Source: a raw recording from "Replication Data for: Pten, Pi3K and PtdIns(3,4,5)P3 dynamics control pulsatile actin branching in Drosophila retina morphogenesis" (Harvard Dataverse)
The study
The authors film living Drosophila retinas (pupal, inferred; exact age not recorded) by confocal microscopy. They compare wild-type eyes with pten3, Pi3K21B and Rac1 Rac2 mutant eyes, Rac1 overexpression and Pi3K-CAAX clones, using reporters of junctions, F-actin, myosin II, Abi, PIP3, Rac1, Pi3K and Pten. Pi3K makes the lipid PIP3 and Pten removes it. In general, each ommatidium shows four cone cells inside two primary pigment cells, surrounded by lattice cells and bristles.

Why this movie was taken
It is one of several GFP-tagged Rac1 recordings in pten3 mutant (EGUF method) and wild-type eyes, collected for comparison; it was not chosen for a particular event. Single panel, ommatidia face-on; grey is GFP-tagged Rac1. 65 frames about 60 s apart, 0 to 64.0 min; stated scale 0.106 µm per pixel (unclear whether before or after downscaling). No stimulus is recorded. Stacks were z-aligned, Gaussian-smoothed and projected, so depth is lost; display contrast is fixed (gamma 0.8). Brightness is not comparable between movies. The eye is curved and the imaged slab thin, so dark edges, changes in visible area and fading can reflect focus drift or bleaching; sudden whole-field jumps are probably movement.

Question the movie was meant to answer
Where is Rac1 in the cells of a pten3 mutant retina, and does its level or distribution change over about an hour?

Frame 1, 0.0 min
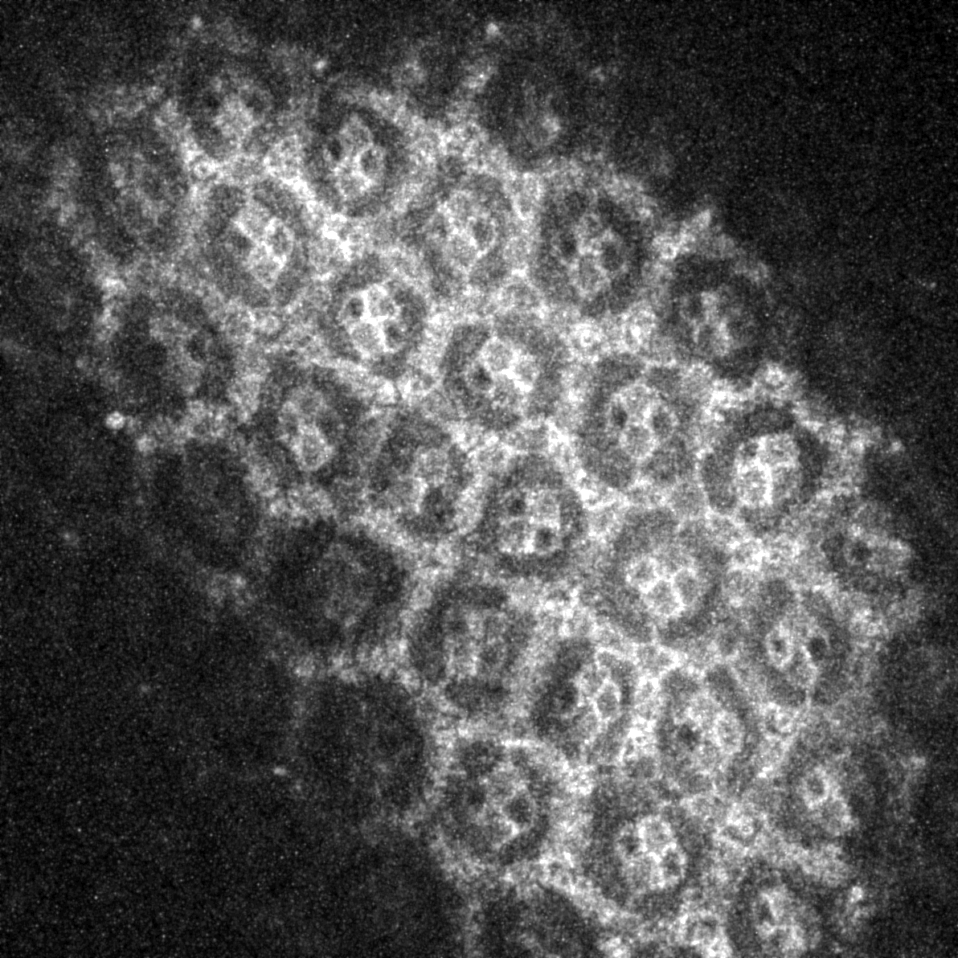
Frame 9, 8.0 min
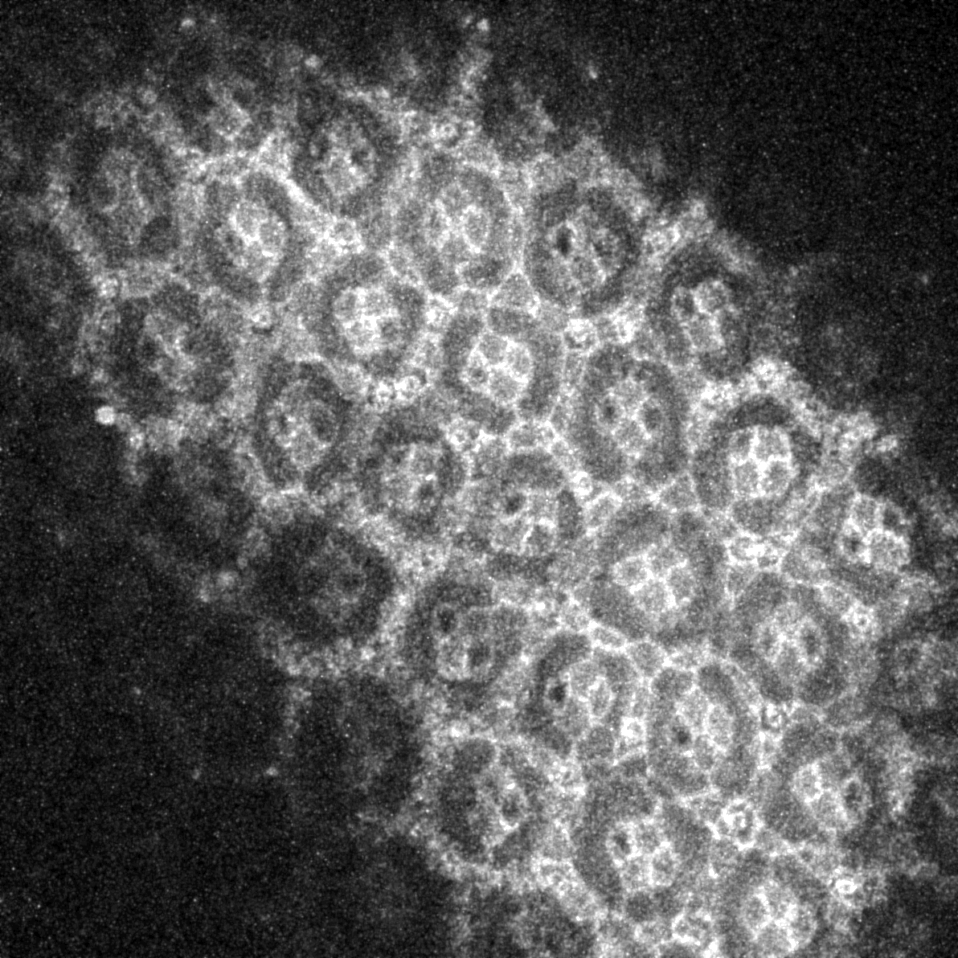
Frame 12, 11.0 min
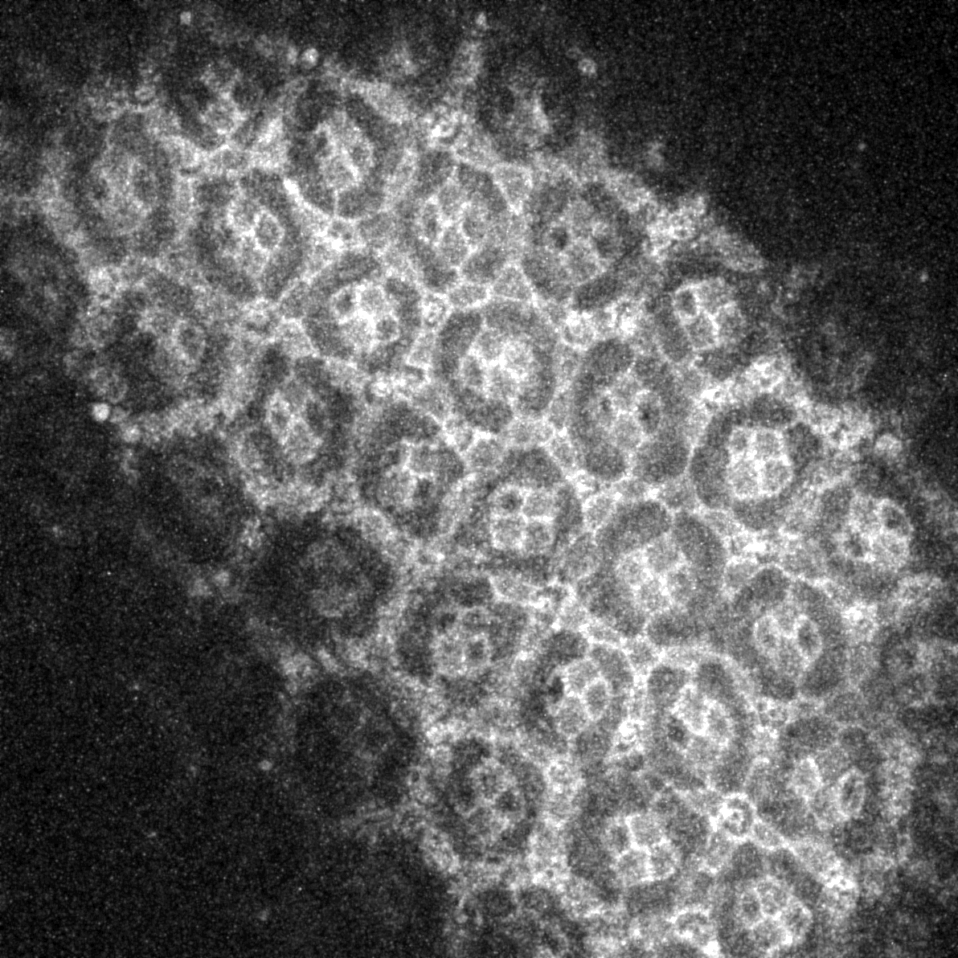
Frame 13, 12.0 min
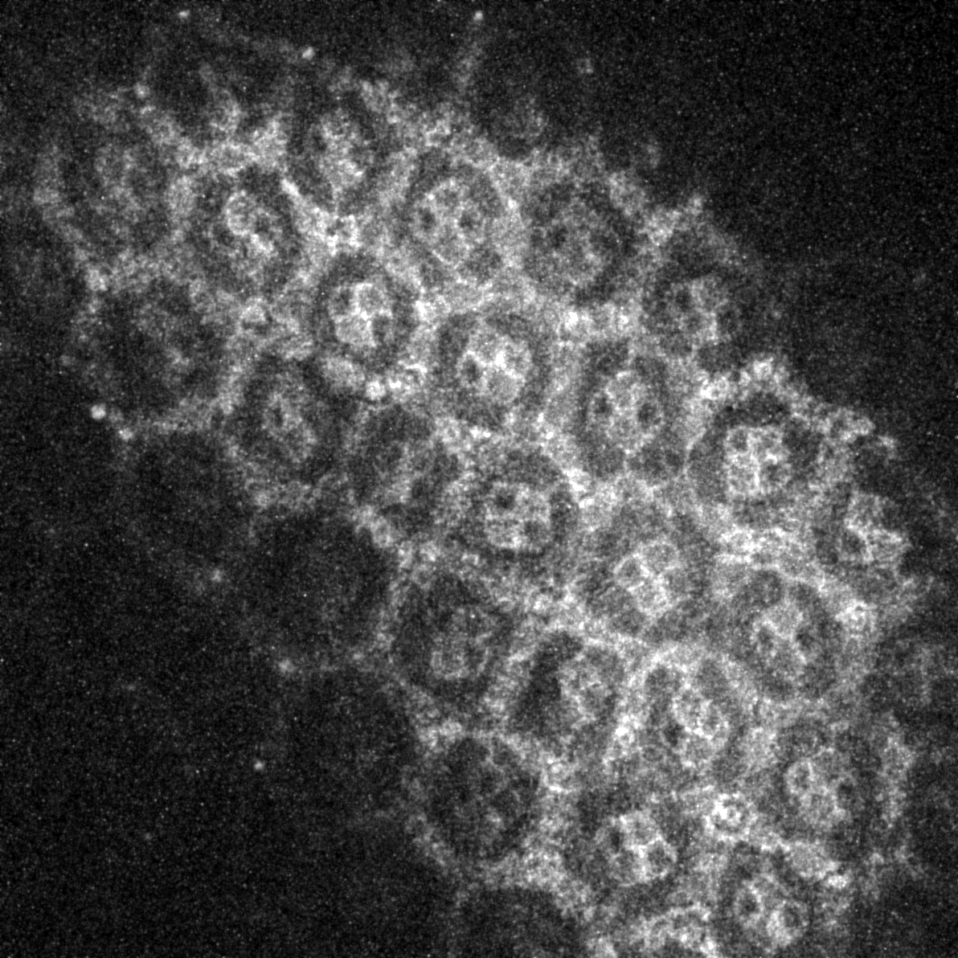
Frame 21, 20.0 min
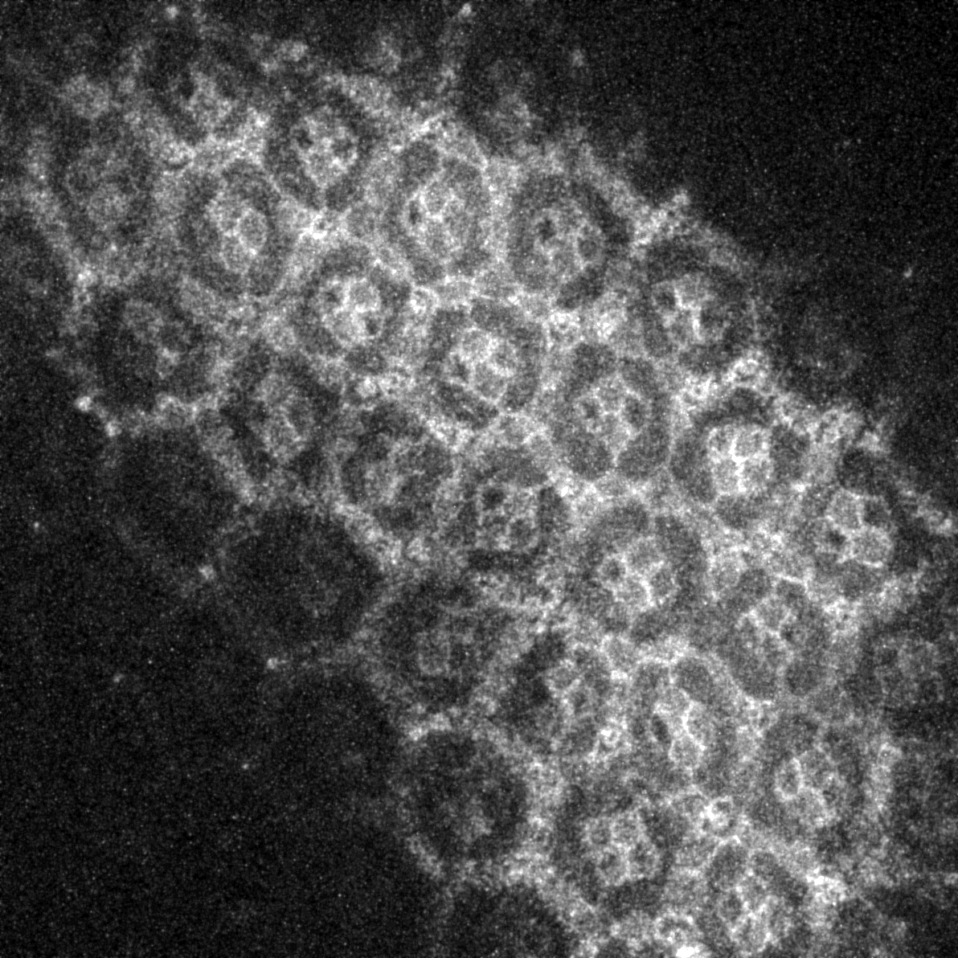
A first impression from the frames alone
Lasting Rac1-poor compartments confined to one opposed pair of cone cells. Seen: dark, rounded, Rac1-poor areas recur in the same opposed cone cells from 0 to 64 min; the other two cone cells of a quartet look evenly filled. Established: the four cone cells are not equivalent in position or contacts. Inference: this pair may hold a large Rac1-excluding organelle, have nuclei at another height, or have a differently shaped apical surface. The background does not predict this cell-subtype difference. Losing pten3 could enlarge such a compartment, but this movie alone cannot show it.

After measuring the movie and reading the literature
Dark hollows in two of four cone cells
In one pten-mutant fly eye, 15 of 17 lens-forming cell groups have a lasting Rac1-poor hollow in one or both cells of the same opposed pair and none in the other two cells; a second mutant eye repeats it, but a third mutant eye and two normal eyes almost lack it, so its cause is untested.

What this cannot decide comes first. Calling the hollows a compartment, or a result of losing Pten, needs unprojected stacks at matched depth, staged animals and organelle markers. None is available. One result already speaks against a simple Pten effect: a third mutant eye shows a hollow in only 1 of 12 quartets.

What is seen is clear. Four cone cells sit at the centre of each ommatidium; two touch in the middle and keep the other two apart. I followed 17 quartets for the whole movie. Hollows occur in 23 of 34 held-apart cells and 0 of 34 touching cells: eight quartets have two, seven have one, two have none. The held-apart cells have about 65% of the signal inside the touching ones, unchanged through the hour. Choosing the pair from junctions alone gives 16 of 17. The first reader was therefore right about the pair and the persistence, but the hollow is often in one cell, mainly the left, and is not restricted to the lower right. The averaged profile rises smoothly to the cell border, so no separate boundary is shown. Published adult anatomy makes the pair anterior and posterior by inference (PMC12167501).

A second mutant movie repeats it in 8 of 12 quartets, usually in one cell. Two wild-type eyes have it in 1 of 16 each. No touching cell has a hollow in any movie.

Could the processing create it? Partly. The movies are projections of a thin slab through a curved eye, so two cells could look empty merely because their surface lies at another height. The hollows are indeed strongest in dim rim quartets (0.57) and weakest in bright ones (0.83). Haze, fading or cell size alone do not fit: touching cells keep the same level at every brightness, and size-matched cells still differ, 0.41 against 0.68 (only four touching cells matched). Pten3 movie 8 and wild-type 4 are maxima of two depths, which may hide hollows, although a simulated merge only weakened them.

Genotype remains open. Wild-type 3, made like the main movie, stays near 1 over an overlapping brightness range. But it is one eye of unknown age, and quartets are not animals. Ordinary position-dependent anatomy, seen at some depths or ages, is my preferred reading.

I found no report of this in the passages and abstracts searched. The source paper could not be read, so it may describe it. What is left as new is narrow: a lasting Rac1-poor hollow limited to cells of the held-apart pair, counted in two mutant eyes.

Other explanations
1. pten3 causes or enlarges it (about 22%). For: main and movie 2 against wild-type 3, p=1.5e-6 and 1.3e-4 (quartets within single eyes, not animals); survives size matching. Against: pten3 movie 8 has it in only 1/12 quartets; both wild-type eyes have an isolated case; one single-projection wild-type eye; ages unknown.
2. Nuclei at different heights (about 10%). For: cell-position specific, stable. Against: about 1.9 um is small for a nucleus (general knowledge). No nuclear marker.
3. Projection, tilt, drift or bleaching alone (about 15%). For: a thin projected slab could make two cells look empty merely because their surfaces lie at another height; H/C varies with place and, weakly, within a quartet (rho 0.34); left/right inequality follows x in wild-type 4 (rho 0.87) and movie 2 (0.80). Against pure haze, tilt or fading: C/junction stays 0.61-0.63 at every brightness while H/junction falls to 0.34; H is darkest at every sampled time.
4. Labelling bias (small): marks not blind, but the ridge axis gives 16/17.

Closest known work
Nearest: PMC12167501 (opened; adult and P12 retinas): polar and equatorial cone cells meet in an H-shaped junction, with anterior and posterior apart. Same geometry. What is left as new: a persistent Rac1-GFP-poor hollow only in cells of the held-apart pair.
PMC12848579 (opened): curved apical surface of primary pigment cells; shows surface shape matters in this tissue, different cells.
PMC5470715 (opened): cone cells as glia; no anterior/posterior difference in the passages read.
PMC4728308 (opened): Rac1 promotes Rab5-dependent endocytosis of Crumbs in fly trachea; different tissue.
PMC514490 (abstract only): large vacuoles corresponding to macropinosomes, other cells.
Only passages around search words were read in these papers.

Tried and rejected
- Max-merge simulation: pixelwise maximum of two times 20 min apart barely changes H/C (main 0.67 to 0.69; movie 2 0.79 to 0.82); merging with a copy shifted 10 px raises it to 0.86 and 0.85. So merging could weaken hollows if depths differ laterally, but this did not by itself bring H/C to the 0.97 of pten3 movie 8. True second depths were not available.
- Brightness bins as a depth match: the gap from wild-type 3 remains, but brightness is a crude proxy and the dimmest wild-type bins hold 2-4 quartets.
- Tilt slopes: similar for both pairs in most movies, so no pair-specific tilt effect was shown; in movie 2 the left/right slope was steeper.
- Ridge axis disagreed with mine in 1/17, 2/12, 3/16 (one a tie), 1/16 and 0/12 quartets (main, pten3 2, wild-type 3 and 4, pten3 8).
- Background subtraction had no effect because the background level is zero.
- Ommatidial spacing as an age proxy: biased by which quartets I marked; not used.
- Left out: quartet 9 of movie 2, 8 of the 20 tracked in movie 8, and 1 of 17 in wild-type 4, where four cells were not clearly marked.

